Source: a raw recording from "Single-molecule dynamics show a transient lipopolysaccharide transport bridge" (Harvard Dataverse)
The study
The authors label one subunit of the machine at a time (LptA, B, C, D or E) and film single molecules in bacteria, inferred to be live Escherichia coli. These proteins carry LPS from the inner to the outer membrane. Some cells carry altered or extra Lpt proteins, or have LPS synthesis blocked by inhibiting LpxC; each has controls.

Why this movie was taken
It is one of several untreated controls for LpxC inhibition, from a collection made to measure subunit movement and spot lifetimes; its slow frame rate matches the lifetime recordings. Grey is fluorescently labelled LptB, the cytoplasmic ATPase of the inner-membrane complex (subunit inferred from strain numbers; tag and dye unknown). TIRF lights only the cell side next to the coverslip; outlines are not shown. Single panel, 30.7 µm wide, 0.080 µm per pixel; 150 frames, 0.50 s apart, 0 to 74.8 s, the start of a 200 s recording. No stimulus during the movie. Lightly smoothed, static background subtracted, fixed contrast, no bleach or drift correction. Spots can also vanish by bleaching, blinking or leaving the lit zone; some may be dye on the glass.

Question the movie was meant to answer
Without inhibitor, how do LptB spots behave, and how long does each last in place, for comparison with inhibitor-treated cells?

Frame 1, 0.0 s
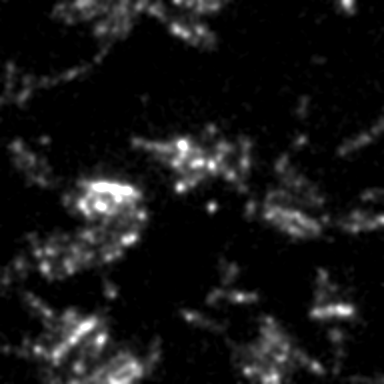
LptB powers the export of LPS from these cells. In other work, two LptB subunits sit on the cytoplasmic face of the inner membrane beneath LptF and LptG and burn ATP, which extracts LPS from the membrane (PMC6744409). LPS then passes through LptC and a periplasmic bridge of LptA to LptD and LptE, which insert it into the outer membrane (PMC8727689). A complex without a bridge should diffuse within the inner membrane, whereas one bridged to the outer membrane should be held nearly still, so how long an LptB spot stays in place can report on bridge lifetime. LpxC catalyses the committed step of lipid A synthesis, and here it is uninhibited, so the machine presumably has substrate to carry. Blocking LpxC led to loss of LptA and LptD in other work (PMC8727689), so bridges may depend on that substrate.

At the start, labelled LptB crowds the lit membranes of single rods and of tightly packed groups of rods, as many overlapping spots over a diffuse haze. The intense bands are roughly 3 to 5 µm long and about 1 µm wide, so they are probably whole rods lying flat and holding many molecules, rather than one edge of a larger cell. The haze probably contains LptB that moves during the exposure, though one frame cannot separate mobile from held molecules. Compact spots inside the groups are candidates for held complexes; the lone spot in the empty gap between groups may be dye on glass.

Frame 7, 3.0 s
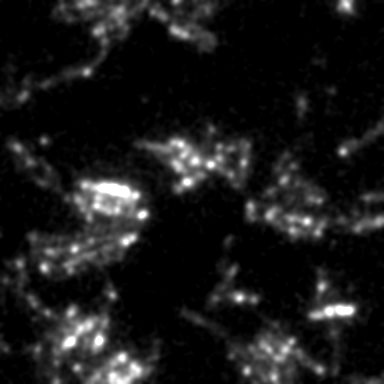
LptB is behaving as two populations: some molecules stay in place for seconds while others redistribute along the membrane between frames. Below the intense band of the brightest cell group, the spots regroup almost every half second, whereas a spot at that group's right edge and an elongated one just below it hold position throughout, the first brightening abruptly at 1.5 s. The persistent ones are candidates for LptB in bridged complexes, and the shifting ones probably belong to unbridged complexes or free LptB. Crowding prevents tracking most individuals, so some apparent movement may be different molecules blinking or arriving.

The brightest spot of the central group keeps its place and dims only slightly by 3.0 s while smaller spots around it rearrange, so it is another candidate site. The lone spot in the gap never moves, halves in brightness at 2.5 s and is gone by 3.0 s; this fits bleaching or blinking of glass-bound dye, and warns that disappearance alone does not show a bridge breaking. The strongest bands persist, but the diagonal rod at lower left resolves into separate spots.

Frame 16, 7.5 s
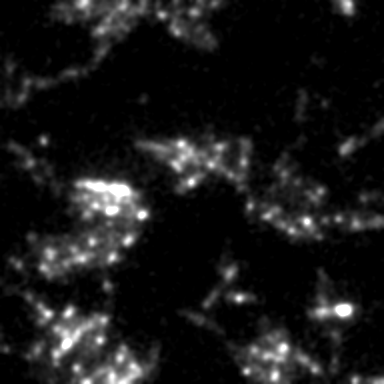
LptB still falls into held and mobile groups, and the held group now shows turnover. The compact spot at the right edge of the brightest cell group has lasted the full 7.5 s, the behaviour expected if bridges to the outer membrane pin complexes. The elongated spot below it becomes a single compact spot by 4.5 s and stays to 7.5 s, probably because one of two neighbouring molecules bleached or left. At 5.5 s a spot appears just below it and holds at steady brightness to 7.5 s, perhaps LptB captured into a bridged complex, though recovery from a dark state would look the same. Elsewhere in this group, the smaller spots keep rearranging.

In the isolated rod at lower right, one end stays intense throughout, while the middle dims between 6.5 and 7.5 s and leaves that end standing out. LptB is probably held or clustered at this end of the cell, with the molecules along the rest of it moving, bleaching or blinking. The lower-left diagonal rod again looks continuous from 4.0 s, so its earlier breakup was probably passing fluctuation.

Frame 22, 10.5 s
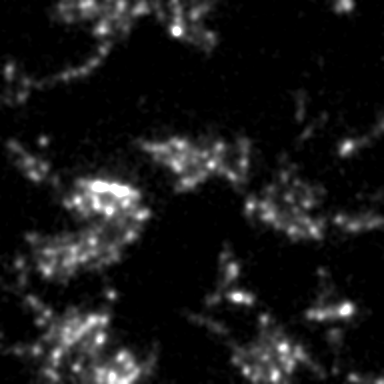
Held LptB is now leaving or darkening at some sites while other sites outlast it, so spot lifetimes clearly differ within one group of cells. The spot that appeared at 5.5 s below the brightest group's right edge is still distinct at 9.0 s, spreads and dims at 9.5 s and is gone by 10.5 s. Roughly 4 s in place could be a bridge that broke and freed its complex, but bleaching would also end it. The longer-lived right-edge spot persists to 10.5 s but is dimmer and has become elongated, so it probably holds more than one molecule. Its neighbour below blurs at 8.0 to 8.5 s before re-forming slightly displaced, so molecules may be exchanging there. A spot in the middle of the lower patch, bright since 7.0 s, stays fixed throughout, a better candidate for bridged LptB.

In the lower-left diagonal rod, the brightest signal jumps from the lower end toward the upper end by 8.0 s, then fades, consistent with mobile LptB along the cell or with unrelated molecules blinking.

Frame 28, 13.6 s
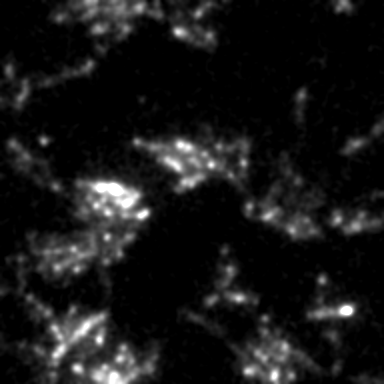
LptB keeps exchanging around a few long-lived sites. The right-edge spot of the brightest cell group has now lasted 13.6 s and regains brightness by 11.5 to 12.0 s, so its earlier dimming was not decay. A single dye would not normally brighten this way, so the site may hold several LptB molecules, either bridged complexes or a cluster, and its persistence could exceed any one molecule's stay.

Just inside that spot, a second one emerges at 11.5 to 12.0 s, peaks near 13.1 s and remains, broader, at 13.6 s. This is probably LptB gathering there, although recovery from dark states is possible. The neighbour below the right-edge spot fades by 11.5 s. The mid-patch spot I thought was bridged drops abruptly at 11.0 s after about 4 s at steady brightness, which fits release of one complex as well as bleaching or blinking of a dye.

In the upper group, the brightest spot dims and elongates over about 1.5 s, suggesting staggered loss from several molecules. A lone spot on the faint rod below the lower patch, steady since 9.0 s, instead vanishes in one step by 12.0 s, as bleaching, blinking or release of a single molecule would do.

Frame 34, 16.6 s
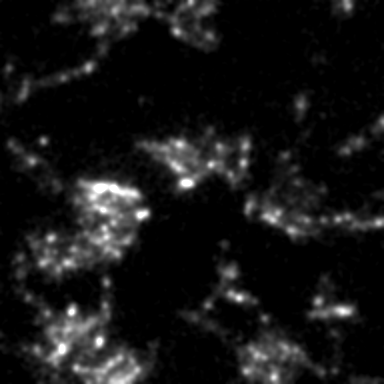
Some LptB stays fixed while the pool around it keeps reshuffling. The right-edge spot of the brightest cell group has now lasted 16.6 s, still fitting a site holding several molecules. The spot that gathered just inside it stays distinct until 14.6 s, then spreads and is lost by about 15.6 s. That is roughly 3 s in place, and the spreading suggests dispersal more than a single dye bleaching.

Two better-isolated candidates for bridged LptB stand out. One spot appears at 14.1 s on the faint rod below the lower patch and stays put at steady brightness to 16.6 s; the other, beside the lower-left diagonal rod, has kept its place since the start though its brightness varies.

The diagonal rod stays continuous to 15.6 s, then fades into separate spots as a nearby spot brightens. On the rod along the central group's lower side, LptB condenses into one spot that is intense by 16.6 s. Both changes probably reflect mobile LptB redistributing along cells, but bleaching and blinking could contribute.

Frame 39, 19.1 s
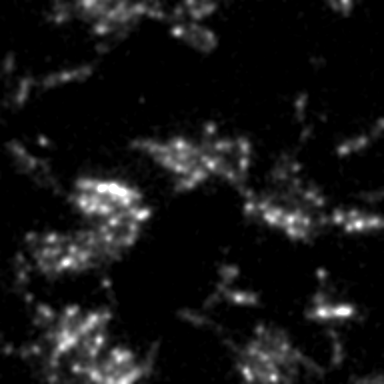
LptB sites now separate more clearly by lifetime. The right-edge spot of the brightest cell group has persisted for 19.1 s, and the spot on the faint rod below the lower patch has stayed put at steady brightness for 5 s since 14.1 s, making it one of the cleaner candidates for LptB in a bridged complex. A spot near the lower patch's bottom edge also holds position throughout and brightens, perhaps through LptB arriving at an occupied site.

The intense cluster on the central group's lower rod proves short-lived: it stays bright to 17.6 s and has broken up by 18.1 s, as expected if several molecules disperse or bleach almost together. In contrast, a compact spot above the lower-left diagonal stays bright to 18.1 s, then drops sharply by 18.6 s, which could be release or bleaching.

Along that diagonal rod, signal peaks at the lower end at 17.1 s, then a streak strengthens toward the upper end by 18.6 s. Mobile LptB probably keeps redistributing there.

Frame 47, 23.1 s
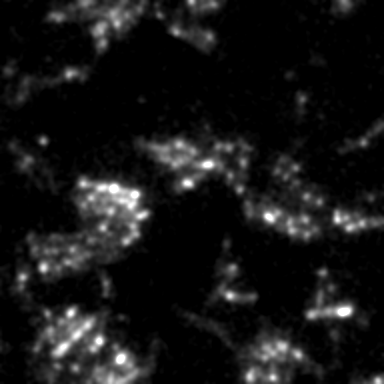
LptB keeps both long-held and exchanging sites. The right-edge spot of the brightest cell group has lasted 23.1 s. In the lower-left group, the spot beside the diagonal rod keeps its place, despite briefly brightening and elongating at 20.1 to 20.6 s, and a compact spot nearer the bottom brightens at 19.6 s and stays fixed. Both fit bridged LptB, though several molecules may share each site.

The lower patch's bottom-edge spot holds until 21.1 s, then drops abruptly by 21.6 s, through release, bleaching or blinking; another appears at the patch's left end by 22.6 s. The spot above the diagonal, which dropped at 18.6 s, is bright again from 19.6 s, so that drop was probably blinking or exchange at an occupied site rather than its end.

On the faint rod below the patch, a second, dimmer spot appears by 20.6 s about 0.9 µm farther along the cell. The first spot keeps its position and brightness beside it, now for 9 s, so it remains one of the cleaner candidates for a bridged complex.

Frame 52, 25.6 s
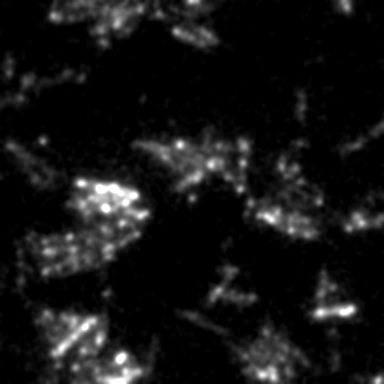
LptB turns over quickly at most sites while a few hold it far longer. The right-edge spot of the brightest cell group has now lasted 25.6 s, and the compact spot near the bottom of the lower-left group has kept its place, so it remains a candidate for bridged LptB. By contrast, the spot at the lower patch's left end, first noted at 22.6 s, weakens sharply by 23.6 s and is lost into the haze by 24.1 s. So brief a stay could mean LptB that paused without being bridged, though bleaching or blinking would look the same. On the faint rod below the patch, the cleaner candidate fades from 23.6 s and is gone by 24.6 s after about 10 s in place, while its dimmer neighbour stays. This could be a bridge breaking or a dye bleaching.

Inside the brightest group, a spot becomes intense at 25.1 s, probably through LptB gathering or leaving dark states. The spot beside the diagonal holds until 24.6 s, then dims and elongates, so it may contain more than one molecule. Along the diagonal rod, the brightest signal shifts from the lower end to the upper by 24.6 s and evens out by 25.6 s, again consistent with mobile LptB.

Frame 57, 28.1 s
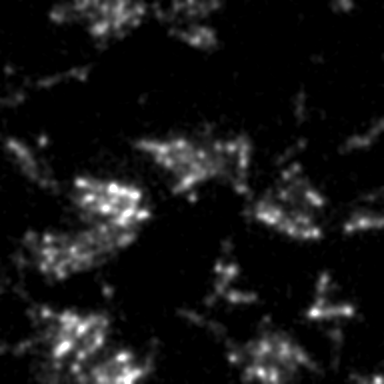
LptB still turns over around a few sites that outlast the rest. The right-edge spot of the brightest cell group has now lasted 28.1 s. The spot that became intense inside this group at 25.1 s keeps its place and stays bright, so it has been held for at least 3 s. From 27.1 s, signal gathers just inside the right-edge spot and forms an elongated cluster by 28.1 s, probably from mobile LptB converging. Long-occupied sites also end: part of the group's upper band, bright since the start, dims abruptly by 27.1 s, and the intense end of the isolated rod dims at 28.1 s after more than 24 s. Release or bleaching at shared sites would explain both.

The spot beside the lower-left diagonal contracts from its elongated form into one intense spot at 26.6 s, then weakens in place by 28.1 s. This supports a site with more than one molecule, some passing through or blinking. The bright compact spot near the bottom of that group also holds position, becoming a little smaller. Meanwhile the diagonal rod breaks into spots by 27.1 s and brightens at its lower end, again consistent with redistribution.

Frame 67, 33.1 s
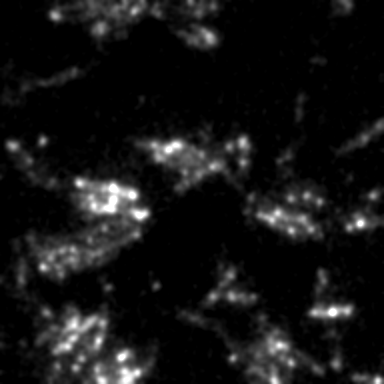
LptB still exchanges quickly around a few lasting sites. In the brightest cell group, the cluster just inside the right-edge spot dims by 30.6 s, a bright spot abuts the site at 31.1 s, and the site itself is brightest at 32.1 to 33.1 s, as if LptB had joined it, though unrelated blinking could look alike. It has now lasted 33.1 s, which supports a site that outlives individual visits but does not show that any one molecule stayed bridged. The spot inside this group, intense since 25.1 s, holds its place to 33.1 s. Signal along the upper band merges into an intense streak at 30.6 s, then separates into spots by 32.1 s as a chain strengthens toward the group's interior, probably through mobile LptB regrouping.

Two spots off the cells show what dye can do without a bridge. One just below the central group, steady and fixed for about 6.5 s, vanishes in a single step at 32.1 s. A new one in the gap, seen from 29.1 s, dims by about half at 32.1 s and recovers at once. Both are probably dye on the glass, so fixed stays of seconds with abrupt ends are not proof of bridging. The compact spot near the bottom of the lower-left group stays bright but elongated.

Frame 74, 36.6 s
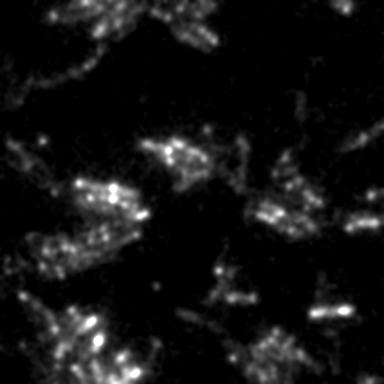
LptB keeps moving along the cells while a few sites hold their signal. The brightest cell group's right-edge spot has now lasted 36.6 s, and two spots inside this group also stay in place throughout. The upper of the two widens and brightens at 35.6 to 36.1 s, then is compact again, probably as a visiting molecule joins and leaves. The bright lower band beside them fades from 34.6 to 35.1 s, so neighbouring LptB is less lasting; it includes the inner spot that had held since 25.1 s, about 9 s in all. A spot at the lower patch's left end holds to 34.6 s and drops by 35.1 s, consistent with release, bleaching or blinking.

In the lower-left group, signal concentrates at the diagonal rod's upper end from 35.1 s while its lower end dims by 36.6 s, and the elongated spot beside it condenses into one intense spot. A faint chain also fills in along a rod on this group's outer side by 36.6 s. Mobile LptB gathering along these cells would explain both, although blinking or entry into the lit zone could contribute.

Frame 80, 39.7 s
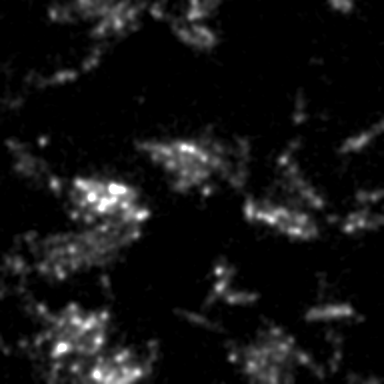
LptB again reshuffles quickly along the cells while a few sites persist. The brightest cell group's right-edge spot has now lasted 39.7 s. The two fixed spots inside that group diverge: the upper one has been elongated since 37.1 s, while the lower holds until 38.7 s and is replaced by a cluster nearer the group's interior at 39.2 s. This suggests that LptB left or darkened there as others gathered nearby.

In the lower-left group, the intense spot beside the diagonal shrinks at 39.7 s to a compact spot that stays in place, as if extra molecules had left or darkened around a held core. Along the diagonal rod, the upper-end signal evens into a streak by 38.2 s, and the lower end becomes intense by 39.2 s. The chain on the outer rod fades by 38.2 s, so that gathering was transient.

The isolated rod loses its bright left end abruptly at 39.2 s, after that site had stayed bright for some 12 s, probably through dispersal, release or bleaching of LptB there. The small compact spot above the short band, between the cell groups, stays fixed throughout at steady brightness, making it a better-isolated candidate for bridged LptB.

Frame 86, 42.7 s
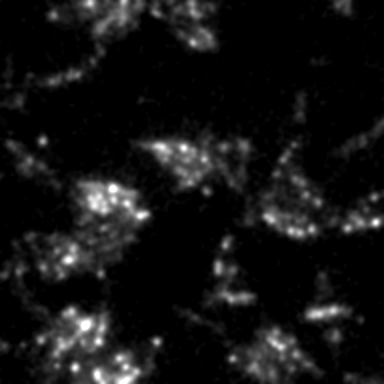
LptB continues to gather and disperse within seconds around a few lasting sites. The brightest cell group's right-edge spot has now lasted 42.7 s. Inside that group, the elongated upper spot merges with nearby signal into a broad cluster by 40.7 s, then shrinks to one compact spot by 42.2 s. Its surroundings fall away while a core remains, consistent with visiting LptB leaving or bleaching around molecules held more firmly.

In the lower patch, which was mostly haze, signal builds from 41.7 s into a distinct spot by 42.7 s, probably through local arrival or recovery from dark states. A small spot also appears just below the patch by 42.2 s, on the faint rod there. In the lower-left group, a streak condenses by 40.7 s into a spot that then stays nearly in place for 2 s, a possible capture. The intense spot on the lower part of the diagonal rod holds to 41.7 s, stretches into a streak at 42.2 s and is lost by 42.7 s, which suggests dispersal of several molecules.

My better-isolated candidate above the short band persists but has elongated along its cell, and a new spot lies above it, so it may not be a single complex.

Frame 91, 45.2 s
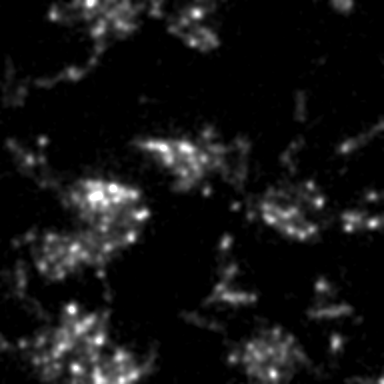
LptB leaves or darkens at several recent candidate sites while the brightest cell group's right-edge spot reaches 45.2 s. In the lower-left group, the compact spot I called a possible capture opens into a streak at 43.2 s, after about 2.5 s in place. Spreading along the line suggests several mobile LptB molecules had converged there, which weakens the capture reading. Two other spots in this group, at its upper and right sides, keep their places, though the upper one is elongated until 43.7 s and dims briefly at 44.7 s.

The candidate above the short band leaves its place at 43.2 s, when a dimmer spot lies about 0.6 µm farther along the same cell, and both are gone by 43.7 s. It had held steady since 35.1 s, almost 8 s. Elongation and then displacement before loss would fit LptB released from a bridge and diffusing away, although bleaching and a different molecule nearby could look the same. The newer spot above it persists. In the lower patch, the spot seen at 42.7 s loses its distinct form at 43.2 s, and another flares at the patch's right edge at 45.2 s, probably through LptB arriving or recovering from a dark state.

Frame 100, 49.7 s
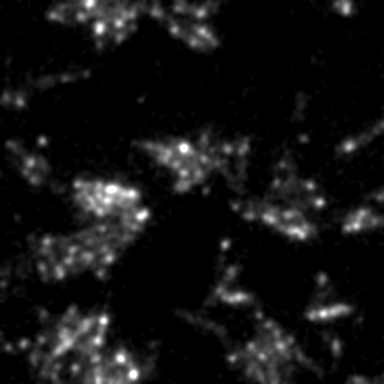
LptB keeps spreading and regrouping around a few lasting sites, and the brightest cell group's right-edge spot has now lasted 49.7 s. A second spot appears just inside it at 46.7 s and is lost by 48.7 s, another brief visit, or a molecule leaving a dark state and then bleaching. The spot that flared on the lower patch's right edge is gone by 45.7 s, when a streak lies farther along that edge, suggesting mobile LptB. An intense spot within this patch at 46.2 s broadens and is lost by 48.2 s, while the small spot just below the patch stays in place at steady brightness throughout.

In the lower-left group, the right-edge spot is joined by a streak along its rod at 48.2 s, and by 49.2 s a second spot shines about 1.6 µm along while the first has kept its place. LptB may have moved along the cell and stopped at the new site, leaving the first site occupied. The group's upper spot fades to near loss by 49.7 s. In the central group, the upper-left streak dims while one compact spot stays in place, consistent with mobile LptB dispersing or bleaching around more firmly held molecules.

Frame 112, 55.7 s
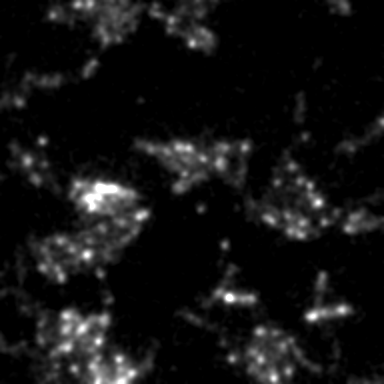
LptB keeps exchanging around lasting sites, and the lower patch now offers a fresh candidate for capture. A spot there is distinct by 52.2 s and stays in place to 55.7 s while its neighbours rearrange, as LptB joining a bridged complex might, though a molecule leaving a dark state would look alike. It brightens from 55.2 s, so a second molecule may have joined. The small spot just below the patch also keeps its place and brightness.

The brightest cell group's right-edge spot has now lasted 55.7 s. A chain of spots extends inward from it at 53.7 s and is largely gone a second later, again suggesting brief visits by mobile LptB. Inside this group, a second bright site holds from 51.7 s and is part of a broad cluster by 55.7 s.

The central group's compact spot, which I read as more firmly held, lasts to 53.2 s, weakens abruptly by 53.7 s and gives way to a short streak. Release, bleaching or blinking followed by new arrivals could explain this. The lower-left diagonal rod brightens at 54.7 s, then breaks into spots, while the lower right-edge spot beside it persists.

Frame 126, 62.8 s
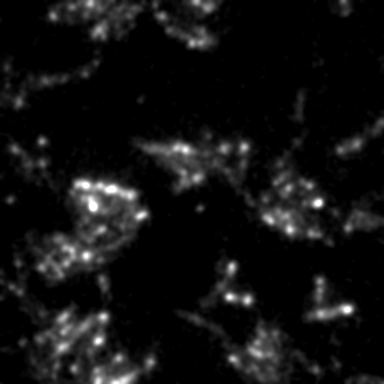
LptB's capture candidate in the lower patch has now stayed in place for more than 10 s, from 52.2 to 62.8 s, outlasting its surroundings. A neighbouring spot brightens at 58.2 s but is no longer compact by 61.7 s; a dimmer spot was there before and signal remains after, so this was probably a visit to an occupied site. The longer stay fits a bridged complex, without excluding replacement at one site. The small spot just below the patch vanishes in one step by 59.2 s after about 16.5 s at steady brightness, the cleanest single-molecule-like stay so far, although bleaching could have ended it as easily as a bridge breaking. Later signal there lies lower and becomes elongated, so it is probably not the same molecule returning.

In the brightest cell group, the broad inner cluster has shrunk to an elongated core by 57.2 s that then stays, consistent with mobile LptB dispersing or bleaching around held molecules. Its right-edge spot reaches 62.8 s. The lower-left diagonal rod forms a streak from 56.7 s and then dims, while both right-edge spots beside it persist. In the isolated rod, signal fades at the left end by 58.2 s and becomes intense at the right by 60.2 s, again suggesting redistribution or unrelated blinking.

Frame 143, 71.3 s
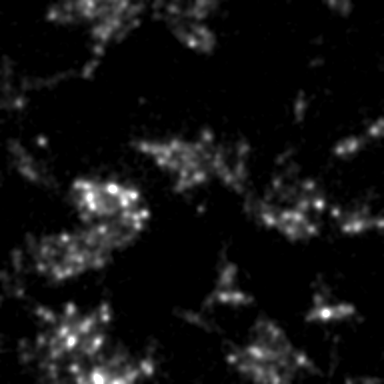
LptB's longest-watched site changes form: at 65.3 s the brightest cell group's right-edge spot loses its centre, leaving two dimmer spots about 0.8 µm apart in place of the single elongated one. So at least two sites had been unresolved there, and the molecules between or overlapping them left or darkened together. A short chain of neighbours joins them by 71.3 s. The inner core keeps its position but alternates between compact and elongated, so it probably also holds several molecules with visitors.

The lower patch's brightest compact spot is lost by 63.8 s, after about 11 s in place, as signal strengthens beside it. Bridge breakage with release would fit, but so would bleaching or blinking. A dimmer spot between this patch and the brightest group stays fixed to 71.3 s at fairly steady brightness and now fits bridged LptB better. A compact spot on the edge of the cell group to the right of the central group also stays fixed, but its brightness varies, so it may hold several molecules.

In the lower-left group, the upper right-edge spot lengthens from 67.3 s and is two spots by 71.3 s, which argues against a single held complex. In the isolated rod, signal shifts from the right end leftward, again suggesting redistribution or unrelated blinking.

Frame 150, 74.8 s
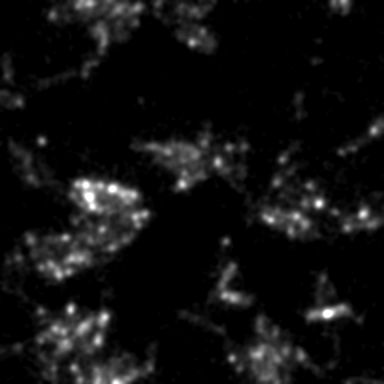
LptB ends the interval with a reshuffling pool around a few lasting sites, much as it began but dimmer: signal over the cell groups has fallen by roughly 15 to 40% since the start, as gradual bleaching would produce. At the brightest cell group's right edge, the two spots fuse briefly at 72.8 to 73.3 s and are separate again at 74.8 s, so the place stays occupied while its occupants may change. Both long-lived spots, between the lower patch and this group and on the edge of the right-hand group, stay fixed without clear loss. They still fit bridged LptB, although several molecules or replacement could explain such long occupancy.

In the lower-left group, a spot at the bottom right flares at 71.8 to 72.3 s and is lost by 73.3 s, through release, bleaching or blinking. The upper right-edge pair becomes one spot, a streak and then one spot again, as several molecules at one site might. A new spot above the short band holds from 72.3 s.

Without inhibitor, LptB stays thus range from under a second to many seconds; crowding and bleaching prevent reading them directly as bridge lifetimes.

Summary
LptB is the ATPase that powers LPS extraction from the inner membrane. In other work, LptA bridges the complex to the outer membrane (PMC8727689), so bridged LptB should be held and unbridged LptB should diffuse. In these uninhibited cells, lying as single rods and tightly packed groups, a reshuffling LptB pool surrounded a few lasting sites. Along individual rods, signal merged into bands and broke up within seconds: a cluster in the central group was intense at 16.6 to 17.6 s and dispersed by 18.1 s. Other spots stayed longer and then ended abruptly. One on a faint rod held from 14.1 s and had gone by 24.6 s, one in the lower patch from 52.2 to 63.3 s, and one just below it, at nearly constant brightness, from 42.2 to 58.7 s. The brightest group's right-edge site lasted from 0.0 s to about 65 s while dimming, brightening and gaining neighbours, then resolved into two spots about 0.8 µm apart, so it held several molecules. Signal over the cell groups fell by roughly 15 to 40% over the interval, as bleaching would produce, but the behaviour showed no clear change.

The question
The movie answers partly. Without inhibitor, LptB shows both apparently mobile and held behaviour. Spots followed from frame to frame lasted about 1 s on average; nearly 3% stayed at least 5 s, against 0.2% when the frame order was scrambled, so held spots are real. Two other untreated recordings gave similar values, 3.5 and 3.7%. Clear stays last about 3 to 4 s (5.5 to 9.0 s; 9.0 to 11.5 s), 8 to 17 s (35.1 to 42.7 s; 14.1 to about 24 s; 42.2 to 58.7 s), and a few sites stay occupied for most or all of the 75 s. Site persistence is not molecule lifetime: crowding, blinking, bleaching and replacement blur individual stays. Fixed spots off the cells, probably dye on glass, also lasted from at least 2.5 s to about 20 s before vanishing, and one off-cell object lasted throughout. Dye behaviour alone therefore spans the stays seen on cells, so they cannot be read as bridge lifetimes. The counts are crowding-dependent and are not a corrected lifetime distribution, and effects of LpxC inhibition need treated cells of matched spot density.

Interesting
1. LptB may return to preferred sites. The right-edge site, the spot beside the lower-left diagonal rod and a spot in the upper band of the brightest group outlast their fluctuations. They could be bridge clusters or places where membrane geometry gathers signal. Confidence is high for persistence, low for cause. Sparse labelling, with an LptA or LptD label in a second colour, would test this.

2. One LptB candidate above the short band held steady from 35.1 s, stretched along its cell at 42.7 s, lay about 0.6 µm away and dimmer at 43.2 s, and was gone by 43.7 s. This could be release from a bridge followed by diffusion, rather than bleaching in place. Confidence is low, because a second molecule could give the displaced spot. Faster imaging would show whether the path is continuous.

3. LptB may redistribute along a single rod: the isolated cell had one end bright to about 27.6 s, the other from about 26 to 38.7 s, and was bright near its centre at 74.8 s. Its recoveries argue against irreversible bleaching alone, but blinking or tilt into the lit zone remains possible. Confidence is low to moderate. Faster imaging, photobleaching recovery, and fixed cells as a blinking control would test it.

